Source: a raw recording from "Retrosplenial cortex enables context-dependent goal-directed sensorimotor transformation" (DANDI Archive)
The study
Thirsty head-fixed mice lick for water within 1 s of a 3 ms deflection of one whisker, rewarded in only one of two background noises (alternating every 20 trials); licking after a 10 ms tone is always rewarded. The authors ask how context changes cortical activity from sensation to movement.

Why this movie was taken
One of many sessions imaging calcium-indicator or calcium-insensitive control mice; not chosen for its content. Awake mouse PB178, left dorsal cortex through cleared skull, widefield; jRGECO1a (inferred; brighter means more population calcium, no single cells). One dF/F panel, -2.7% (black) to +7.3% (white), relative to each pixel's 25th percentile. Anterior right, lateral up, midline bottom; top right corner outside the brain. Pixels 27.8 µm; 200 frames, 0.15 s apart (15 raw frames averaged), 0-29.85 s. Pink noise (whisker unrewarded): whisker deflection 2.9 s (first lick ~3.4 s, no water); no-stimulus trials 11.4, 19.5 (first lick ~19.7 s, no water) and 26.7 s. Other movements unlisted. Approximate atlas positions (x from left, y from top, %): whisker S1 36,42; S2 34,26; tongue/jaw M1 74,52; whisker motor 70,81; retrosplenial 43,90. No haemodynamic, motion or bleaching correction; blood volume also alters brightness.

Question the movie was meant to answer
Does cortical fluorescence change around the whisker deflection, licks and no-stimulus trials, and if so where and when?

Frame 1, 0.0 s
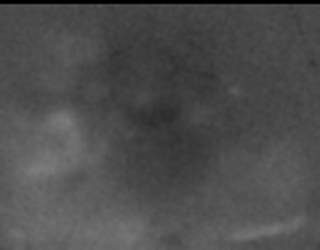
This is the left dorsal cortex of an awake, thirsty mouse, where jRGECO1a pools calcium from many neurons' cell bodies and processes, so each patch reports population activity rather than single cells. In other work on this pathway, a whisker deflection reaches whisker S1 through brainstem and thalamus, then S2 and whisker motor cortex within tens of milliseconds. Tongue/jaw M1 helps drive licking, and movement itself often raises calcium across much of dorsal cortex. In pink noise the whisker goes unrewarded, so the deflection at 2.9 s tests how far a sensory signal spreads and whether it is followed by lick-related activity. The no-stimulus trials ask what the cortex does without that input.

Nothing has been delivered yet, and the cortex is near its low baseline but not uniform. Central somatosensory cortex, including the zone just anterior to whisker S1, is slightly below baseline, while posterior cortex, probably visual or parietal association areas, holds a modest patchy elevation that continues weakly toward retrosplenial cortex. This probably reflects ongoing spontaneous activity or arousal, though slow blood-volume changes could contribute. The thin streak along the frontal midline is more likely a vessel than active neurons. Whisker S1 and tongue/jaw M1 show no focal activation.

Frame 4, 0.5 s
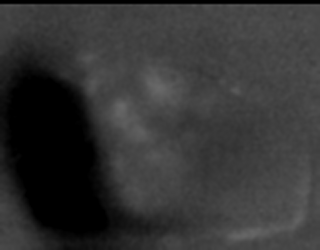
Somatosensory cortex becomes active well before the whisker deflection. By 0.2 s calcium rises in a band medial and anteromedial to whisker S1, probably limb and trunk cortex, and in a weaker posterolateral patch. The medial band then fades, while small foci near whisker S1 and in more anterior, probably nose or mouth S1, stand out by 0.5 s. With no stimulus given, this shifting pattern fits self-generated movement such as whisking or a posture change, or spontaneous activity; the movement itself is not recorded here. Tongue/jaw M1 stays quiet, so there is no sign of lick-related activity.

Between 0.3 and 0.5 s the signal over probable visual and adjoining retrosplenial cortex plunges below scale, so its true depth is unknown. That is faster than blood volume normally changes. Synchronous quieting of the local neurons and something blocking the light are both possible, and one view cannot separate them. A neuronal cause is plausible because, in other work, visual and retrosplenial cortex of awake mice share brief bouts of 5 Hz voltage oscillation (PMC12894671).

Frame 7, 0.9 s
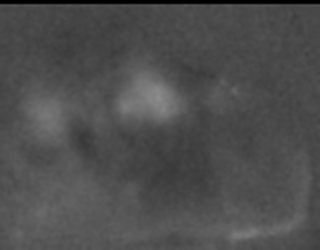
Activity concentrates in face-related somatosensory cortex, still with no stimulus delivered. The focus in probably nose or mouth S1 strengthens mainly from 0.8 to 0.9 s and joins activity at the edge of whisker S1 in one broad patch, while the medial band, probably limb and trunk cortex, fades. This fits whisker or snout movement, or something touching the face, exciting neighbouring parts of the body map. Spontaneous activity is also possible. Tongue/jaw M1 and whisker motor cortex show no comparable rise, so licking is still not indicated.

The posterior signal swings quickly: low at 0.5 s, mostly recovered at 0.6 s, low at 0.8 s and nearly clear by 0.9 s. A cycle of about 0.3 s is the shortest this sampling can follow, so the true rhythm may be faster. An oscillation of visual and retrosplenial neurons would produce it, whereas an object would have to enter and leave twice; an optical cause is not excluded. Between drops a posterolateral patch, probably visual cortex, stands above baseline, as the active phase of such a rhythm would.

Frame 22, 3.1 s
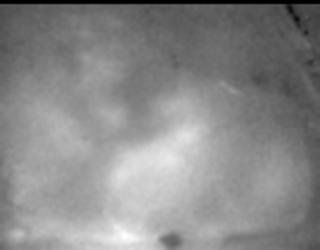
Whisker S1 answers the deflection, and much of dorsal cortex joins almost at once. In the first view after 2.9 s, at 3.0 s, calcium jumps by about 3% in a focus at whisker S1 and in a smaller one near S2, both near baseline in the previous view. In other work a whisker deflection evokes just these two foci before activity spreads (PMC8285666). Limb and trunk, retrosplenial, whisker motor and frontal cortex start rising in the same view. By 3.1 s limb and trunk cortex overtakes the whisker foci, leaving them modest within a broad elevation, so the deflection probably triggered, or coincided with, a body movement or arousal response. Tongue/jaw M1 climbs before the first lick at about 3.4 s but without a distinct peak, so lick preparation cannot be isolated. The jump is fast for blood volume, though sharp new edges at the skull and midline suggest tissue shift.

Earlier, the posterior drop returned at 1.1 s, shrank to an island with tissue recovering behind it, and cleared by about 1.8 s, which fits local silence better than a blocking object. Probable visual cortex then rose through 2.7 s, so cortex was already active when the whisker moved.

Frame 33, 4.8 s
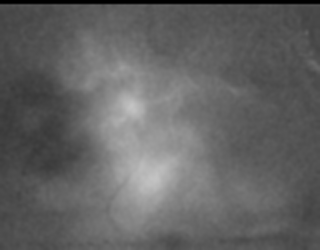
Cortical activity shifts from a broad rise to strong activation of the probable limb and trunk cortex, more consistent with a body movement than a lingering whisker response. At 3.5 s, just after the first lick, the probable nose or mouth S1 and tongue/jaw M1 reach their highest levels so far, within a broad frontal elevation, fitting orofacial movement or touch. Whisker S1 has meanwhile declined from its response to the deflection, and whisker motor cortex has no distinct peak.

The limb and trunk band then surges, exceeding the display range by 3.9 s and again from 4.2 to 4.5 s while frontal cortex declines. It contracts to a core at 4.5 s and weakens, though it is still clearly active at 4.8 s. A focus near S2 brightens from 3.8 to 4.2 s. Whisker S1 climbs a second time, to about 4% at 4.2 s, with no second deflection, and still holds a focus at 4.8 s; whisking or touch during the body movement probably drives it, though the cause is unseen.

Midline edges ease as the tissue probably settles. Probable visual activity fades and drops slightly below baseline by 4.8 s, from local quieting or an optical change.

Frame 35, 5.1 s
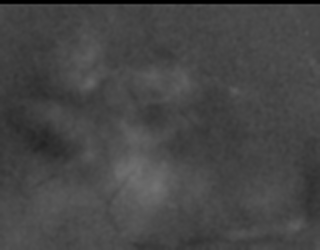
Cortical activity ends quickly, with whisker S1 falling silent slightly before the probable limb and trunk cortex. Whisker S1 drops from about 3.4% at 4.8 s to baseline by 5.1 s, ending more than a second of raised activity rather than one brief burst, so the whisking or touch that probably sustained it seems to stop. The limb and trunk core outlasts it, then weakens by 5.1 s to a faint elevation, probably because the body movement or its sensory feedback is ending.

The fall needs no special explanation if this mouse expresses the indicator from a transgene: in other work jRGECO1a fluorescence halves in 110-180 ms in Thy1 transgenic lines, against about 390 ms after viral expression (PMC6181368). Rising blood volume after the earlier surge could also darken the cortex, but more slowly.

Tongue/jaw M1 and whisker motor cortex stay near baseline, giving no sign of renewed licking. A small residual focus persists posterior to S2. The dip over probable visual cortex shrinks to a narrow band, as quiet tissue recovering from its edges would.

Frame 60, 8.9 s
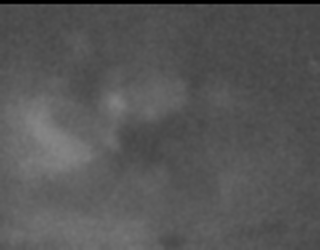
With no stimulus since 2.9 s, activity moves through separate parts of the body map, probably following self-generated movements. From 5.7 to 6.2 s whisker S1 is below baseline, while a focus in probable mouth S1, posterolateral to tongue/jaw M1, rises and strengthens by 6.3 s. This fits mouth or tongue movement or touch, although tongue/jaw M1 has no distinct peak. That focus weakens by 6.9 s. The limb and trunk cortex then peaks at 7.5 s and fades by 8.2 s, perhaps with a brief limb movement, while frontal cortex stays low. By 8.9 s whisker S1 has a small focus beside a broader, fainter face-related patch, probably from whisking or touch.

Probable visual cortex swings from raised at 5.7 s to below scale at 6.3 s, partly recovers at 6.9 s, and is raised again at 8.9 s. Roughly three-quarters of the tissue that goes dark at 6.3 s had been active at 5.9 s, and at 6.9 s an active patch borders a dark one. A drop confined to the same territory as the activity favours synchronous quieting of visual neurons. Shading, blood volume and tissue shift may still contribute.

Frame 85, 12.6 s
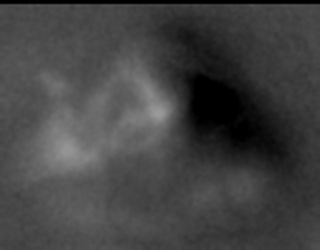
Posterior and face-related cortex swing between strong activity and deep quiet without a stimulus. Probable visual cortex fluctuates, then surges between 10.8 and 11.4 s and collapses within about 0.15 s. At that moment, just after the 11.4 s no-stimulus trial, probable nose, mouth and whisker S1 plunge together at 11.6 s, then rebound to well above baseline by 11.7 s. With nothing delivered, this looks like an internally generated burst and pause spreading from visual to face cortex, or an arousal change.

By 12.0 s activity is raised across probable mouth S1 and the frontal motor areas, with a focus anterior to whisker S1. This fits orofacial movement, although no lick is listed for this trial. From 12.5 s mouth S1 and tongue/jaw M1 fall steeply, below scale at the core by 12.6 s, while a probable nose S1 focus at the border and two weak patches near whisker motor cortex stay active.

The steep drop occupies territory active 0.6 s earlier and beside active cortex, so synchronous local silence is plausible here too. Its depth could also include blood volume, which darkens cortex after activity, or shading; the midline streaks at 10.8-12.0 s hint at tissue shift.

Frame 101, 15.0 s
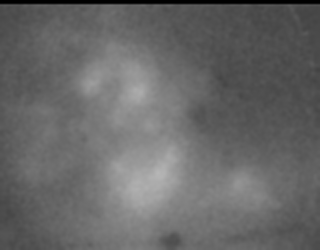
The cortex comes out of its mouth-area silence and, by 15.0 s, enters a broad active state led by the probable limb and trunk cortex, with no stimulus given. Beside the silent tissue, probable nose S1 fires a compact, bright burst at 12.9 s and then falls below baseline by 13.2 s. The drop over mouth S1 and tongue/jaw M1 shrinks from 13.1 s and has largely lifted by 14.3 s, while activity shifts among patches around whisker S1. This recovery takes well over a second, slow enough for blood volume to contribute.

Between 14.6 and 15.0 s calcium rises across much of the dorsal cortex, with peaks in limb and trunk cortex, at two spots bordering whisker S1 and S2, and in frontal cortex just anterolateral to whisker motor cortex. This probably reflects a body movement with whisking or arousal; tongue/jaw M1 has no distinct peak, so licking is not indicated. The limb and anteromedial frontal pairing resembles 3.1 s, so that broad part of the earlier response does not require a whisker deflection.

New drops appear near the midline at 13.1 s and in posterior cortex at 14.6 s, then clear within about 0.5 s. That is faster than blood volume usually changes, so brief local silence is plausible, though midline edges suggest tissue shift around 13.1 s.

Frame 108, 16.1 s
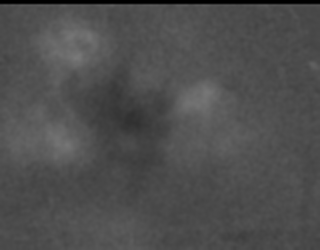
The broad active state drifts back through the body map and then collapses, leaving whisker S1 below baseline. The frontal focus fades by 15.2-15.3 s, while activity in the probable limb and trunk cortex extends laterally into a continuous band through whisker S1, and patches light up in probable visual cortex. This resembles a posteriorly travelling wave, although feedback from successive limb and whisker movements could recruit these areas in the same order.

Somatosensory activity has mostly gone by 15.6 s, but visual cortex stays active until 15.9 s and weakens by 16.1 s. The whisker S1 dip deepens at 15.8 s and spreads by 16.1 s across territory that had just been active. That supports synchronous local silence after the burst, though a vascular contribution cannot be excluded.

Meanwhile, a patch posterolateral to S2, probably auditory cortex, persists, and probable mouth S1 rises, fitting orofacial movement or touch. Tongue/jaw M1 has no distinct peak.

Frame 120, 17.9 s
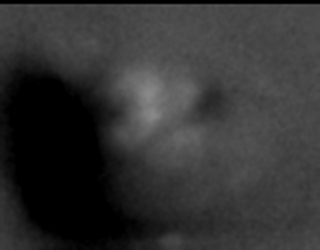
Quiet moves through posterior and then face cortex before face and limb somatosensory cortex takes over by 17.9 s, with no stimulus given. A drop centred near retrosplenial cortex at 16.4 s gives way by 16.6 s to one over probable visual cortex. At 16.8 s probable nose and mouth S1 and the neighbouring edge of whisker S1 fall silent too, below -2%, and mouth S1 recovers within about 0.15 s. Visual activity rebounds from its lateral side and peaks at 17.2 s alongside mouth S1, as linked quiet and active phases would produce. By 17.9 s a much larger drop, well below scale, spans visual and adjoining retrosplenial cortex. The smaller drop at 16.6 s left tissue behind it near baseline, making an object entering from the posterior edge less likely and fitting synchronous local silence. Its speed and depth still leave room for an optical contribution.

Mouth S1 activity shifts medially at 17.6 s, then its former focus falls below baseline as probable nose S1, anterior to whisker S1, and a weaker forelimb patch light up. Changing facial and limb movements could produce this sequence. Tongue/jaw M1 shows no focal rise, so licking is not indicated.

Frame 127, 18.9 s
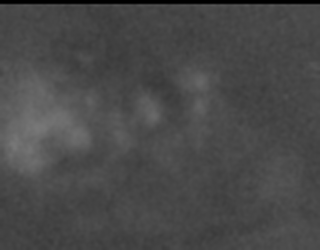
Visual and adjoining retrosplenial cortex cycle between quiet and activity several times before the quiet lifts, while face cortex goes from one burst to small, weak foci. The posterior drop nearly clears at 18.0 s, returns at 18.1 s, shrinks to a notch by 18.3 s, deepens again at 18.6 s and has gone by 18.9 s, leaving probable visual cortex moderately active. This repetition argues against a single silence following a burst. It could be a local rhythm: in other work, awake mouse visual cortex shows bouts of 5 Hz oscillation accompanied by retrosplenial cortex (PMC12894671), too fast for 0.15 s sampling to resolve. Transgenic jRGECO1a can fall by half in 110-180 ms (PMC6181368), so such swings could survive in the calcium signal, though blunted. An optical cause remains possible; blood volume is too slow.

Probable nose S1 peaks at 18.0 s, dims, partly rebounds at 18.3 s, then dips by 18.8 s between weak foci, including one in mouth S1. Repeated facial movement could explain this. Tongue/jaw M1 has no distinct peak, so nothing yet foreshadows the lick near 19.7 s.

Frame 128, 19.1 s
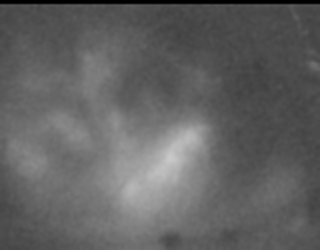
The probable limb and trunk cortex switches on abruptly, rising from near baseline to the strongest activity in view within about 0.15 s. The active band runs from posteromedial to anterolateral, the usual order of hindlimb to forelimb in the S1 map, so much of the body representation seems to be recruited together, probably by a posture change or limb movement. New irregularities at the midline and the skull edge suggest that the tissue shifted at the same moment, which supports movement but may distort signals there.

Weaker activity extends to the edge of whisker S1 and to a patch just posterior to S2, while the small face foci fade and visual cortex keeps its patches. A faint anteromedial frontal rise repeats the pairing seen at 3.1 and 15.0 s. This onset precedes the 19.5 s trial, so it again shows that the pattern needs no whisker deflection. Tongue/jaw M1 remains low about 0.6 s before the lick, so body movement may precede licking here, but a causal link is unproven.

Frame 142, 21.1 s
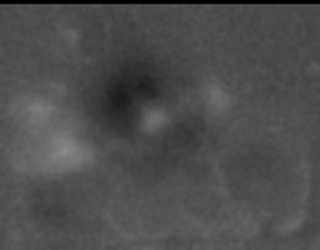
Around the unrewarded lick near 19.7 s, activity shifts from the body map to the mouth, much as at 3.5 s but with no whisker deflection. The limb and trunk band is still strong at 19.4 s, then contracts to a posteromedial core by 19.8 s. At 19.5 s probable mouth S1 and frontal cortex, including tongue/jaw M1, step up together and peak by 19.7 s, without a distinct tongue/jaw M1 focus; a patch in probable visual cortex brightens too. This supports an orofacial, rather than whisker-driven, origin for the mouth and frontal pattern. The rise leads lick detection by about 0.2 s, but the tongue may already be moving, so command and mouth feedback cannot be separated.

Mouth S1 outlasts the limb activity at 20.1 s; a weaker limb and trunk burst follows at 20.4 s, probably another body movement. Probable visual cortex dips briefly at 20.6-20.7 s and then reactivates. Whisker S1 quiets in turn, beginning anteriorly at 20.7 s and deepening across it by 21.1 s, while a small probable nose S1 focus persists at its border. Such sharp local contrast favours synchronous silence over shading, with blood volume possibly adding to the depth.

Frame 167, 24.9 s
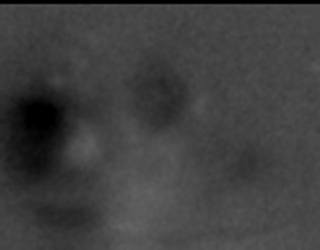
Whisker S1 leaves its silence within about 0.7 s, and the cortex passes through visual, face and limb activity before separate areas fall quiet, all without a stimulus. At 21.8 s foci appear in and beside whisker S1, with a stronger one in probable mouth S1 that lasts to 22.2 s, fitting whisking with mouth movement or touch. Mouth S1 then dims and whisker S1 activity shifts posteriorly by 22.4 s, while probable nose S1 dips below baseline at 22.5 s. Mouth and nose S1 are active again at 23.7 s. Tongue/jaw M1 has no distinct peak, so licking is not indicated.

Probable visual cortex stays active through 23.1 s, dips at 23.6 s and recovers. The limb and trunk cortex lights up at 24.2-24.3 s, probably with a body movement. Visual cortex then plunges twice, reaching below scale at 24.5 s and again at 24.9 s with partial recovery between; the first plunge extends medially toward retrosplenial cortex, the second comes with shallower drops in nose S1 and medial posterior cortex. Repeated plunges with spared tissue between areas argue against one blocking object and favour pulsing local silences, though optical or vascular contributions remain possible.

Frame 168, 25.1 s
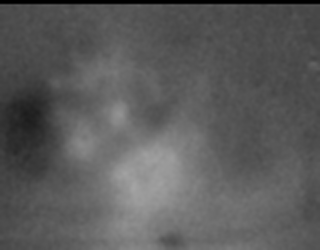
The probable limb and trunk cortex re-activates within about 0.15 s, and whisker S1 and tissue near S2 join it without any stimulus. The limb and trunk response is the broadest and strongest. Whisker S1 gains a small, distinct focus, and a patch between it and visual cortex, already weakly active at 24.9 s, strengthens. A body movement with whisking or touch would explain this, as could a spontaneous burst. A faint anteromedial frontal rise repeats the earlier pairing, while tongue/jaw M1 stays low, so licking is not indicated.

The local silences end unevenly. The medial posterior drop has gone and nose S1 keeps only a remnant, but visual cortex remains well below baseline, though less deeply. This separate recovery supports distinct local events and is too fast for blood volume alone. A new dark spot near the midline, probably a vessel displaced by tissue shift, is consistent with movement but makes signals there less reliable.

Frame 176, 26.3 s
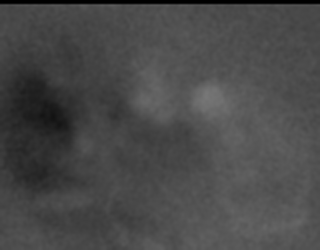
The body-movement burst ends and activity passes to the face map, with no stimulus given. The probable limb and trunk cortex stays active through 25.6 s, fades diffusely by 25.8 s and sits near baseline at 26.1 s. Its decline overlaps with a brief rise between whisker S1 and visual cortex, strongest at 25.5 s, and a patch near S2 that lasts slightly longer. From 26.1 s, probable nose and mouth S1 are the main active areas, and the mouth focus becomes more compact, fitting snout or mouth movement or touch. Tongue/jaw M1 has no distinct peak.

Probable visual cortex recovers by 25.5 s, then goes quiet again: a compact drop at its anterolateral border at 26.1 s expands posteriorly and medially by 26.3 s. Beginning as an island within near-baseline tissue favours spreading local silence over an object entering the view, though an optical contribution remains possible. The midline dark spot disappears as the limb activity ends, consistent with tissue settling after movement.

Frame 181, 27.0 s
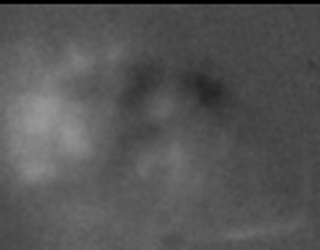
The cortex swaps states: visual cortex goes from deep quiet to strong activity while the face map falls silent. The visual drop deepens into retrosplenial cortex at 26.4 s, mostly lifts by 26.6 s, returns at 26.7 s and clears by 26.9 s. Such pulsing fits the repeated swings near 18 s better than the single spreading silence I favoured at 26.3 s, though an optical contribution remains possible. Activity at the quiet region's anterior edge then extends into visual cortex, which brightens broadly by 27.0 s, perhaps as rebound excitation.

Foci appear in and around whisker S1 from 26.4 s, and tongue/jaw M1 rises weakly at 26.6 s, fitting facial movement before the no-stimulus trial at 26.7 s. By 26.9 s probable nose S1 and the anterior whisker border fall silent. At 27.0 s the dip persists there and a second covers mouth S1, with a weak active focus between them, favouring local silences. Weak limb activity emerges, but no whisker-map or licking-like response follows trial onset.

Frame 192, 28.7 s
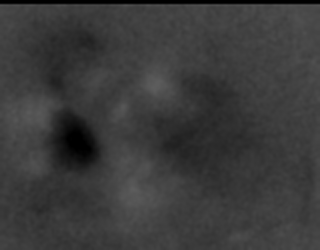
Face-map silence gives way to mouth and then limb activity, and a sharply local silence follows in visual cortex, all without a stimulus. The mouth S1 dip eases at 27.2 s while the nose S1 dip persists; the quiet then deepens in nose S1, below -2% at 27.5 s, and extends into mouth S1 by 27.6 s, so one quiet zone probably moves through the face map. By 27.9 s only a remnant persists anterior to whisker S1, and at 28.1 s mouth S1 is active, as rebound excitation or orofacial movement could produce. Tongue/jaw M1 has no distinct peak, giving no sign of licking.

Probable visual cortex strengthens to 27.9 s and fades from 28.1 s. The limb and trunk cortex rises as it fades and peaks at 28.2 s, probably with a body movement. From 28.5 s visual cortex's anterior part plunges, reaching below scale by 28.7 s between weakly active neighbours; by then the limb burst has mostly gone and probable forelimb cortex is slightly below baseline. That favours synchronous local silence over shading and is too fast for blood volume alone, though an optical contribution remains possible.

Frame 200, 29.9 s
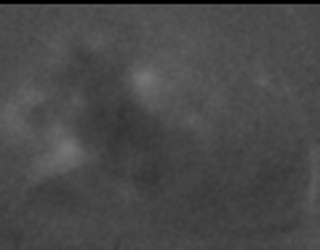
The quiet zone in visual cortex gives way to activity, region by region, as the recording ends. The anterior drop persists at 28.8 s. By 29.1 s that tissue is weakly active while a second drop occupies posterolateral visual cortex, peaks near 29.3 s and clears by 29.7 s. The anterior part then strengthens to a focus by 29.9 s and the posterolateral part rises above baseline, so activity returns in the same order the areas fell quiet. A silence travelling posteriorly, followed by rebound excitation, would explain this. An object leaving the view could also shift the drop, but would not by itself explain the rebound.

Probable auditory cortex, posterolateral to S2 and slightly low at 28.8 s, activates briefly at 29.4 s. Activity anterior to whisker S1 reaches probable forelimb cortex at 29.4 s, then narrows to a focus anterolateral to whisker S1, fitting facial or limb movement. Tongue/jaw M1 stays low, so nearly 30 s end with strong fluctuations that need no whisker stimulus.

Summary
Sensory and motor maps in dorsal cortex exchange activity during sensation and movement, and jRGECO1a reports this as pooled calcium. The cortex was active before any stimulus, in limb/trunk and face S1 (0.2-0.9 s). The whisker deflection was followed at 3.0 s by foci in whisker S1 and near S2, and by a broad rise that continued through the lick at about 3.4 s. A limb/trunk surge then exceeded the display range between 3.9 and 4.5 s and had mostly faded by 5.1 s. Smaller limb/trunk bursts came without a stimulus at 7.5, 15.0, 19.1, 24.2, 25.1 and 28.2 s, probably with body movements. Mouth S1 activity accompanied both listed licks and also occurred without one. Probable visual cortex alternated between bursts (11.4, 17.2, 27.9 s) and deep drops (0.5-1.5, 6.3, 17.9-18.6, 24.5, 24.9, 26.4 s), while face and whisker S1 dipped separately (11.6, 12.6, 16.8, 21.1, 27.5 s). The recording ended with visual cortex and a focus anterolateral to whisker S1 active (29.9 s). Self-generated movement and internal state probably drove most of this, but the behaviour was not recorded here.

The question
Partly answered: yes, fluorescence changed, first in the whisker areas. At 3.0 s, within about 0.25 s of the deflection, whisker S1 and a spot near S2 rose by about 3%, the sharpest joint local rise of these areas in the recording. A similar whisker S1 focus followed most deflections in this mouse's other session and in three other jRGECO1a mice, but none of three in a calcium-insensitive control, so it is probably a neuronal sensory response. By 3.1 s limb/trunk, retrosplenial and frontal cortex dominated; broad rises at 15.0 and 19.1 s without a deflection show that this part cannot be assigned to the whisker. Around the licks (3.5 and 19.5-20.1 s), mouth S1 became active and frontal cortex, including tongue/jaw M1, rose diffusely, starting before lick detection; command and feedback cannot be separated. Face S1 dipped about 0.15 s after both no-stimulus trials without licks (11.6 and 26.9 s), but similar dips at 6.2, 16.8 and 27.5 s make coincidence likely. The 19.5 s trial came during limb/trunk activity and was followed by a lick. One deflection, no rewarded-context comparison and uncorrected blood volume and motion limit the answer.

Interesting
1. Visual cortex, often with retrosplenial cortex, repeatedly dropped far below baseline and recovered within fractions of a second (0.5-0.9, 18.0-18.9, 24.5-25.1 s). Several drops filled the same territory that lit up during bursts, drops recurred in this mouse's other session, and the one control examined changed mainly at the brain edge and along vessels. This favours synchronous local silence or an undersampled oscillation, like the 5 Hz bouts shared by visual and retrosplenial cortex in other work (PMC12894671), over blocked light. Confidence is moderate. Test with the unaveraged frames, reflectance imaging and local electrodes.

2. Limb/trunk cortex rose together with anteromedial frontal cortex at 3.1, 15.0, 19.1 and 25.1 s, only weakly at 24.2 and 28.2 s, and not at 7.5 s. A shared body-movement or arousal network could recruit both during larger movements. I am moderately confident of the pairing but less so of its cause, as tissue shift accompanied several episodes. Test with motion correction, limb video and pupil tracking, then silence frontal cortex.

3. Activity returned to visual cortex in the order its parts had fallen quiet (28.7-29.9 s), as a travelling silence with rebound would produce. Confidence is low, from one sequence. Test by measuring phase across many events and recording spikes at two sites along the path.

